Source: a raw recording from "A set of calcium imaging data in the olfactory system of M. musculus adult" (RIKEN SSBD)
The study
The authors use in vivo two-photon GCaMP imaging at several stages of the adult mouse olfactory system (sensory neuron cell bodies, their axon terminals in glomeruli, and mitral/tufted cells) to compare activity during nasal airflow and during odors at several dilutions.

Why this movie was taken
It is one trial of an odor series, not chosen for what it shows. The mouse is living and tracheotomized, with artificial sniffing (inferred, one cycle per 0.6 s). GCaMP3, brighter when calcium rises, is in mitral/tufted cells; that these are dendrites in glomeruli is inferred. The odor is methyl benzoate, 1:100 (from the file name). Stimulus times are not recorded; onset near 55 s is inferred from other trials. Both panels show the same 509 x 509 µm field. Left: fluorescence. Right: dF/F against the mean of 48-53 s (black no change; red, yellow, white increases; blue, cyan decreases). 88 frames, 0.429 s apart, cover 39.9-77.3 s of an 81 s recording, as a 3-frame running mean. There is no motion or bleaching correction. Single sniffs cannot be resolved, and flicker or banding may be aliasing.

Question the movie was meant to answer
Does the calcium signal change during the odor trial, and if so where, when and in which direction?

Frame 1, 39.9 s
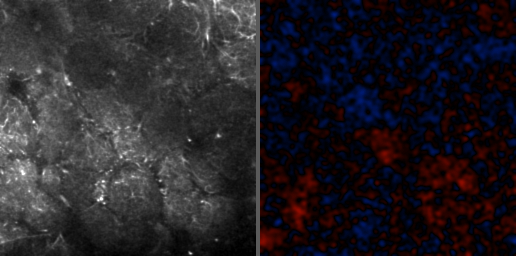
Mitral and tufted cells, the output neurons of the olfactory bulb, are being watched where their apical dendrites probably branch inside glomeruli. The GCaMP3 fluorescence fits this: fine processes and bright puncta fill rounded territories roughly 80-100 µm across, separated by darker seams. In the mouse, sensory neurons expressing the same odorant receptor converge on a few glomeruli and release glutamate onto these tufts, while periglomerular and short-axon cells shape the response by inhibition. The dendrites' calcium therefore reports excitation minus inhibition, glomerulus by glomerulus. Artificial sniffing draws air through the nose at a fixed rhythm, and airflow alone can drive some sensory neurons. The trial asks which glomeruli methyl benzoate will excite or suppress on top of that.

At this point, about 15 s before the inferred odor onset, the network is near its resting level but not uniform. One central glomerulus-sized territory sits slightly above its own later 48-53 s baseline, its neighbour slightly below, and weaker positive patches lie in other territories. Because these departures follow glomerulus-sized domains, they probably reflect ongoing or airflow-driven activity shared by the dendrites of each glomerulus, though sniff aliasing or slow drift could contribute. They cannot be odor responses if the inferred timing holds.

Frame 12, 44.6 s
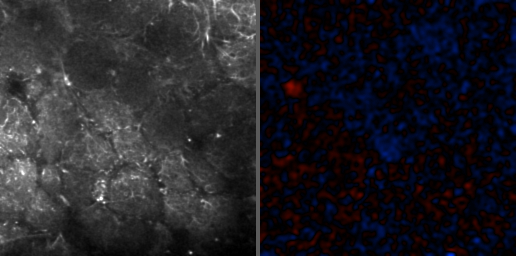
The mitral and tufted dendrites keep fluctuating weakly around rest, with no sustained or field-wide response before the inferred odor onset. The territories do not move together. The central glomerulus sits slightly above baseline, weakens near 41.6 s, recovers at 42.5 s, and is slightly below baseline by 44.6 s. A neighbour stays raised until about 41.6 s, then fades, while another near the field's edge lasts to about 42.9 s. This sign reversal and the staggered timing make slow drift or bleaching a poor sole explanation.

Dendrites within one glomerulus share sensory input and are electrically coupled in other work, so they probably rise and fall as a unit, with each glomerulus following its own airflow drive and local inhibition. Undersampled sniffing or slight tissue movement could still contribute. A compact patch roughly 35 µm across, beside a dark gap, is brightest at 44.6 s. It was weakly raised earlier too, so it may be a small tuft or cell body flickering spontaneously.

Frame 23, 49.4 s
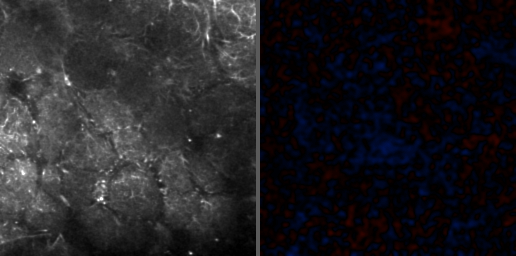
Two groups of mitral and tufted dendrites go through a brief rise in calcium and then settle, still before the inferred odor onset. The glomerulus-sized territory beside the round, puncta-bordered one rises by 45.5 s, peaks near 46.3 s at about 10%, is back near rest by 47.6 s and dips slightly below at 48.5 s. This is its second rise, since the same territory was raised until about 42 s. An oval territory below the dark gap peaks a little later, near 46.8 s, and fades more slowly.

Each rise fills much of one territory, so its dendrites were probably excited together by a short glutamate-driven burst, then shut down by local inhibition and calcium clearance. The averaging and GCaMP3's slow decay would stretch even a brief burst. The two rises of the first territory lie about 5 s apart, far longer than the roughly 1.5 s beat expected from undersampled sniffs. Two other trials with this odor show similar pulses in it at different times, so irregular spontaneous activity is the likelier source.

The compact patch fades as well, so its brightening was transient. By 49.4 s only a weak central dip remains; some of this quiet is expected, since the baseline window has begun.

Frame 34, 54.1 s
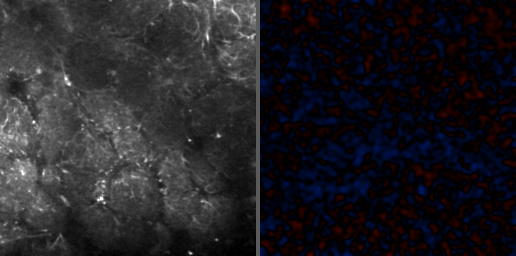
The mitral and tufted dendrites stay near rest up to 54.1 s, with no sustained rise or fall in any glomerulus. This fits an odor onset near 55 s, though part of the calm is built in, because the 48-53 s baseline covers most of this interval.

The central glomerulus still wavers weakly: it is below its mean at 49.4 s, above at 50.2 s, near it at 51.1 s and below again at 52.4 s. These dips, about 3 s apart, are too slow for the roughly 1.5 s beat that 0.6 s sniffs should leave at this sampling. A faint beat of that period does run through the whole resting record, however. It is strong in the central glomerulus, the territory above it and a fibre-rich one at the field's edge, and nearly absent from the puncta-bordered glomerulus. Two other trials show almost the same map, and allowing for the averaging the swings are roughly 6-10%. Airflow therefore probably drives these glomeruli at rest, as it does many in other work (PMC13116878). Breathing movement could share the rhythm but should not respect glomerular borders.

The faint decrease across the middle at 54.1 s crosses several territories and is equally small, so it is not evidence of odor-driven inhibition.

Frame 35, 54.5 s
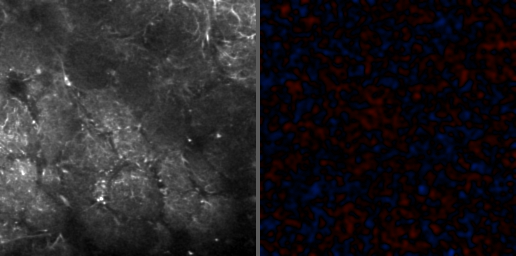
The mitral and tufted dendrites remain near rest, with no clear odor response by 54.5 s. The faint decrease across the middle of the field has gone: the central glomerulus is back at its baseline, and the territory just above it is faintly raised, by about 3%, with weaker, patchy increases nearby. This reversal within 0.43 s supports treating the earlier dip as fluctuation rather than inhibition.

The rise is no larger than the earlier flicker and does not fill one territory evenly. Because neighbouring averaged frames share most of their data, it largely reflects one new raw frame replacing an old one. Sniff-locked input sampled at a different phase, or slight tissue movement, could probably produce it.

If the averaging is centred, this frame could include the first moments after the inferred onset, so an early odor response cannot be excluded. Odor-driven glutamate release should make particular glomeruli keep rising over the next few sniffs, whereas ongoing fluctuation should reverse again.

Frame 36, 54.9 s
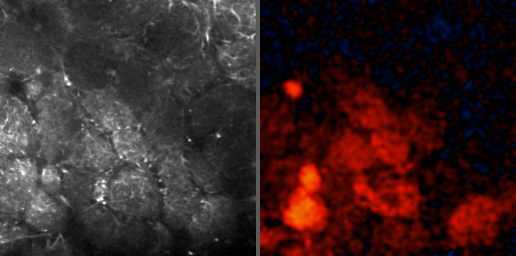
Methyl benzoate has very probably reached the nose: mitral and tufted dendrites in several glomeruli raise their calcium together, far beyond the earlier flicker. The strongest rises fill a territory about 80 µm across and a smaller one just above it, both now brighter in the raw fluorescence too. A small round structure beside the dark gap, probably the compact patch that flickered earlier, also rises, as does a rounded territory near the opposite edge. Central glomeruli rise more weakly, and the puncta-bordered one does so unevenly.

Sharp glomerular borders, without paired bright and dark edges, argue against tissue movement. Sensory axons carrying odor-sensitive receptors are probably releasing glutamate onto these tufts, with graded strength reflecting receptor affinity and local inhibition. Because only one raw frame is new, the averaging dilutes the jump and may place it slightly early, so it fits onset near 55 s. The dim upper field shows no clear response, and its faint decreases are too small to count as inhibition.

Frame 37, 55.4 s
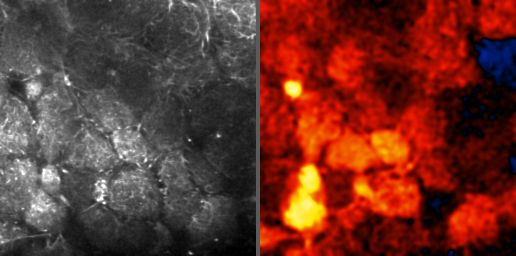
Methyl benzoate's excitation strengthens and recruits more glomeruli, while one glomerulus-sized territory now goes the other way. The mitral and tufted dendrites in the strongest pair and in the compact patch climb to about twice their resting fluorescence. The central glomeruli follow, the small bright one ahead of its neighbour. A tall territory below the dark gap, barely raised at 54.9 s, now responds clearly, at about 34%. The rounded territory near the opposite edge keeps rising more slowly, from about 19 to 31%. Such breadth fits a fairly concentrated odor (1:100) reaching receptors of differing affinity, though averaging smooths the timing.

The upper field, unresponsive at 54.9 s, is now raised by about 20-30%, including one rounded territory; out-of-focus fluorescence may add to the diffuse part. Beside it, a fibre-rich territory at the field's edge falls below baseline with a sharp border and dims in the raw fluorescence. It was among the glomeruli that beat most strongly with airflow at rest, so its dendrites are probably losing some of that activity. Local inhibition could cause this, and so could weaker sensory glutamate release, which accompanied most such decreases in other mouse recordings (PMC8059884). A focus shift is possible, and persistence would strengthen the case for lost drive.

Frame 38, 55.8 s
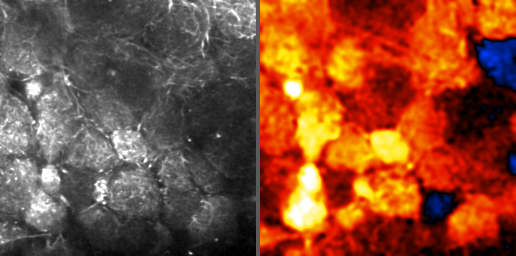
Methyl benzoate's excitation deepens and spreads while suppression becomes more distinct, so the contrast between glomeruli sharpens. Mitral and tufted dendrites in the strongest pair and the compact patch keep climbing. The tall territory below the dark gap now overtakes one central glomerulus, which rises only slightly while its small bright neighbour climbs strongly, to about double its resting fluorescence. These different time courses probably reflect differences in receptor affinity and local inhibition, though running averaging spreads each rise over several frames. The rounded territory near the opposite edge continues its steady rise, to about 45%.

In the upper field, the rounded territory and the area above the dark gap now respond clearly. The territory between the upper and central glomeruli lags: its dendrites were among the early responders at 54.9 s but have barely climbed since 55.4 s, so inhibition or failing input may already be holding them back.

The fibre-rich territory at the field's edge falls further while tissue around it rises, and a small patch beyond the puncta-bordered glomerulus, barely negative before, falls to about 9% below baseline. Such local, persistent decreases favour a loss of drive over a field-wide focus shift. Both places carried the airflow-paced beat at rest, so odor probably takes that activity away, directly or through periglomerular and short-axon cells.

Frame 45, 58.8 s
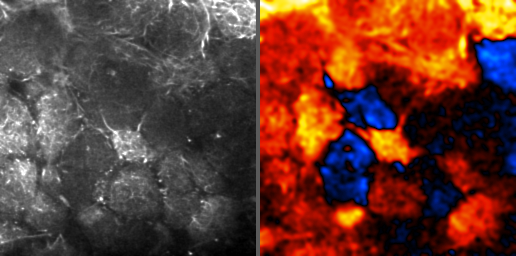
The excitation peaks between 55.8 and 57.1 s and then fades unevenly, while suppression spreads to more glomeruli. The mitral and tufted dendrites in the strongest pair crest first and, like the compact patch, drop to modest elevation by 58.0 s; the upper field crests about a second later. The small bright central glomerulus and a small patch near the puncta-bordered one stay clearly raised, as does the fibre-rich tuft beside the round dark-centred glomerulus.

The neighbouring central glomerulus reverses from clear excitation at 56.2 s to below baseline by 58.0 s, joined by the poorly excited territory beneath it. A territory just above falls first, by 56.7 s. These decreases hold or deepen through 58.8 s with sharp borders, and the fibre-rich territory at the field's edge stays about 25% below baseline with its fibres dimmed. Calcium clearance alone would return dendrites to baseline, so these glomeruli are probably losing the airflow-driven activity they had at rest. Delayed periglomerular or short-axon inhibition could do this, and so could sensory axons that release less glutamate (PMC8059884). Receptor adaptation or presynaptic inhibition could cause the waning elsewhere. Two other trials with the same odor reverse in the same glomeruli, so the pattern is stimulus-driven.

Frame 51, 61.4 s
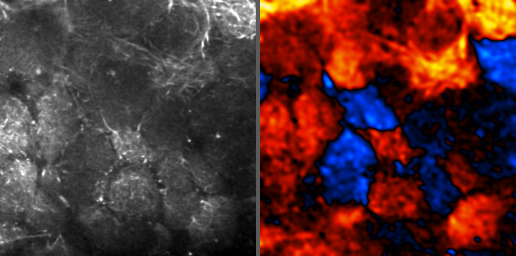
Methyl benzoate's excitation now wanes gradually, but at different rates in different glomeruli, while suppression persists and becomes more complete. Mitral and tufted dendrites in the small bright central glomerulus and the tall territory below the dark gap lose much of their elevation between 58.8 and 60.1 s, then decline more slowly. The fibre-rich tuft beside the round dark-centred glomerulus and the rounded territory near the opposite edge hold nearly steady. This divergence argues against bleaching or indicator decay alone; sensory drive and local inhibition probably differ between glomeruli. With offset unknown, I cannot separate adaptation from odor removal.

The large suppressed glomerulus becomes more uniformly negative as its residual near-baseline spots disappear, and the territory above it stays low. Since the decreases set in, both have also lost the airflow-paced beat they showed at rest, as they do in two other trials. Their dendrites are therefore probably no longer following each sniff, through interneuron inhibition or through weaker sensory input, although fading out-of-focus light from excited neighbours could deepen the dips slightly. A patch at the field's edge beside the dark gap drops below baseline from about 60.5 s; the diffuse decreases in the dim tissue beyond the central glomeruli are weaker and less certain.

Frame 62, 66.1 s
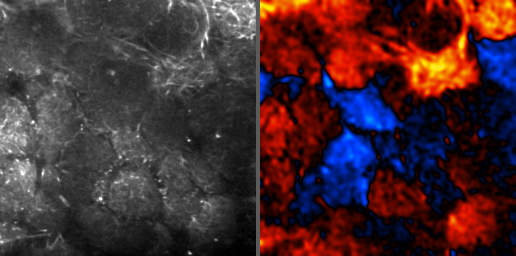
Methyl benzoate's excitation keeps draining from some glomeruli while inhibition holds, so the sustained pattern narrows to fewer active ones. Mitral and tufted dendrites of the small bright central glomerulus lose their remaining calcium: the signal turns patchy around 63-64 s and is weakly below baseline by 66.1 s, as its trunk-like processes dim in the raw fluorescence. The small patch below the large suppressed glomerulus fades mostly by 65 s, and the tall territory below the dark gap declines most after 64.0 s. The fibre-rich tuft stays strongly elevated, and the rounded territory near the opposite edge weakens only slightly.

These staggered declines, without a shared drop, do not mark a clear odor offset; glomerulus-specific adaptation or inhibition is more likely. The two central suppressed territories show no recovery after about 8 s, which suggests continuing inhibition or lost airflow drive rather than a brief rebound. The newer, weaker decreases could partly reflect bleaching or slow focus drift.

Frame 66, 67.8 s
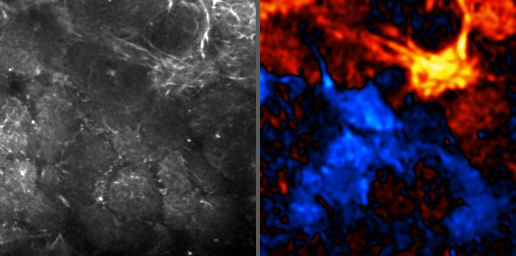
Odor-driven excitation now drops in many glomeruli at once, the first shared fall since the response began. After little change through 67.0 s, mitral and tufted dendrites in the tall territory below the dark gap, its bright neighbour and the puncta-bordered glomerulus sink close to baseline by 67.8 s. The rounded upper territory loses most of its elevation, and the rounded territory near the opposite edge goes from about 17% above baseline to 15% below. Two other trials fall at the same moment, so odor offset near 67.4 s, with sensory glutamate release ceasing, is much likelier than separate adaptation. The undershoot would mean that inhibition or weakened input outlasts the odor.

The opposite change begins at the same time. The fibre-rich edge territory suppressed since 55.4 s returns to baseline, perhaps released from inhibition, and the dim rounded territory beneath it, previously near rest, rises about 9%. The fibre-rich tuft beside the round dark-centred glomerulus brightens from about 66 to 89% along with its incoming processes, as it does in both other trials. An off-response is therefore probable; in other mouse recordings different glomeruli respond during and after an odor (PMC13066794). Processes in the tuft look crisper, but brighter dendrites would, and small bright spots elsewhere keep their sharpness. The two central territories stay suppressed, so release is not universal.

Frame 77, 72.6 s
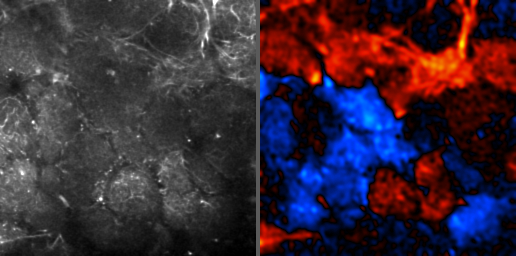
The fibre-rich tuft loses its extra signal gradually: it peaks near 68.3 s at about 93% and falls by more than half by 72.6 s, along with its incoming processes. That far outlasts GCaMP3 decay, so its mitral and tufted dendrites are probably losing a prolonged off-response. The dim rounded territory beneath the edge one, raised at 67.8 s, also returns almost to baseline. The fibre-rich edge territory instead climbs to 15-18% above baseline and stays there, with its airflow-paced beat restored, as release from odor-driven suppression would predict.

Other dendrites move upward too: the puncta-bordered glomerulus and its neighbour rise modestly, and the dim territory between the tuft and the suppressed centre fills in slowly. A small body just above the tall territory brightens steadily, to about 50%. The two central territories stay negative, and the small bright central glomerulus, the strongest pair and the rounded territory near the opposite edge settle 20-28% below baseline. The glomeruli that were excited have now lost their airflow-paced beat as well, so an after-suppression follows their response.

The same sequence appears in two other trials, and compact bright spots stay sharp, so random focus drift is an unlikely cause. Fibres softening in the tuft mostly follow their falling calcium, though slight odor-locked movement cannot be excluded.

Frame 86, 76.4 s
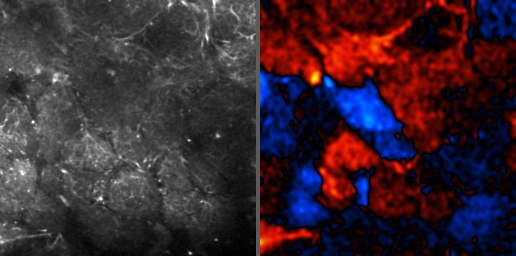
Mitral and tufted dendrites of the large central glomerulus, suppressed since about 58 s, regain their fluorescence. The suppression fades from about 73 s and is nearly gone by 74.3 s; patches are above baseline at 75.2 s, and much of the territory is clearly raised, by about 20%, at 76.0 and 76.4 s. As it recovers, the fine processes of its resting texture reappear in the raw fluorescence. Two other trials show the same recovery, beginning within about a second of this one, so a chance burst or a drifting focal plane is unlikely. About 6-8 s after the inferred odor offset, this glomerulus has probably been released from inhibition or regained its airflow drive, and it overshoots.

The recovery is selective. The smaller suppressed territory just above stays about 28% below baseline, now nearly 20 s after it fell. The small bright central glomerulus and the rounded territory near the opposite edge climb only part of the way back. The fibre-rich tuft keeps losing signal, to about 14%, while a dim rounded territory beyond the small bright glomerulus rises diffusely to about 18%. Such different recovery times within one field suggest that each glomerulus carries its own after-effect of the odor, through local inhibition or lasting adaptation of its sensory input.

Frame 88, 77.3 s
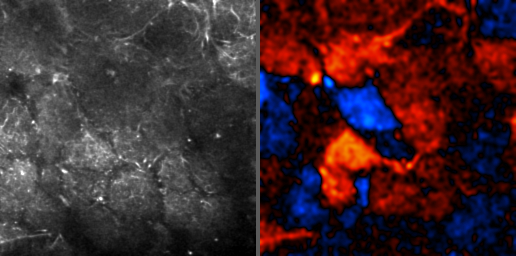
Mitral and tufted dendrites of the large, recently recovered central glomerulus raise their calcium again, more abruptly. The rise builds slightly by 76.9 s, then jumps from about 26 to 37% by 77.3 s, filling its upper part to sharp borders as the raw fluorescence brightens. The averaging dilutes this jump, which comes from one new raw frame. Two other trials with the same odor show a jump of similar size at the same moment, so it is unlikely to be a chance spontaneous burst. Because the airflow-paced beat also seems to return to this glomerulus, the jump may be one beat caught at a similar phase on top of a rebound after suppression.

The small bright central glomerulus returns close to baseline, the fibre-rich edge territory rises by about 10%, and the dim rounded territory beyond the small bright glomerulus gains a little. The fibre-rich tuft does not join in: it continues its decline to near rest. The territory above the large glomerulus stays about 24% below baseline, without its resting beat, so recovery differs between neighbouring glomeruli. The clip ends before these rises can show whether they settle into ordinary airflow-driven activity.

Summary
Mitral and tufted dendrites receive glutamate from odor-sensitive axons, while local interneurons inhibit them; their GCaMP3 signal follows this balance glomerulus by glomerulus. From 39.9 to 54.5 s the dendrites stayed near rest, apart from weak pulses in single territories and a faint airflow-paced beat in some glomeruli. At 54.9 s several glomeruli rose together. By 55.8 s most were excited, strongly in the bright pair and the compact patch, while a few sharply bordered territories fell. Excitation peaked between 55.8 and 57.1 s, then waned at different rates. The large central glomerulus reversed from excitation to a decrease by 58.0 s and recovered only after about 73 s; the territory just above it stayed negative to the end.

Near 67.4-67.8 s many glomeruli fell together, several to below baseline, while the fibre-rich tuft brightened, then lost more than half its signal over about 4 s, and the suppressed edge territory recovered. From about 75 s the large central glomerulus rose above baseline, jumping at 77.3 s. Two other trials repeat this sequence. Odor drive, offset and glomerulus-specific loss of airflow drive probably explain most of it; inhibition and weaker sensory input cannot be separated here.

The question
Yes: the calcium signal changes, and it goes in both directions. Between 54.5 and 55.8 s, weak flicker gives way to strong increases filling many glomeruli, near the inferred onset and with raw fluorescence rising too. Decreases appear from 55.4 s in a few territories, then in central ones by 56.7-58.0 s. They are probably real losses of activity, because the airflow-paced beat disappears from the two central territories as their signal falls. A second, shared change near 67.4 s probably marks odor offset and is followed by off-responses, after-suppression and selective recovery. Random focus drift is an unlikely cause, since the sequence recurs in two other trials and compact bright spots stay sharp, but small odor-locked movement remains possible. With no recorded stimulus times and no blank trial, neither odor specificity nor the exact offset can be established.

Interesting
1. The large central glomerulus switches from excitation to a decrease lasting about 17 s, then rebounds, while the territory above it stays down for about 20 s. Both lose their airflow-paced beat; it seems to return only in the one that recovers. Lasting inhibition or reduced glutamate release could do this. I am confident of the time courses, not of the cause. Imaging glutamate and calcium together, then local GABA receptor block, would separate them.

2. The fibre-rich tuft and its incoming processes brighten near 67.8 s as other glomeruli fall, in all three trials. It is probably an off-response, with moderate confidence. Recorded valve times and varied odor durations, with a calcium-independent marker for movement, should show whether it follows odor offset.

3. Glomeruli that beat with airflow at rest include those that odor suppresses, and others that fall below baseline afterwards. Odor may therefore replace or silence airflow signalling glomerulus by glomerulus. The map of the beat repeats across trials, but it rests on undersampled sniffs. Faster imaging with sniffing on, off and at changed rates would test it.

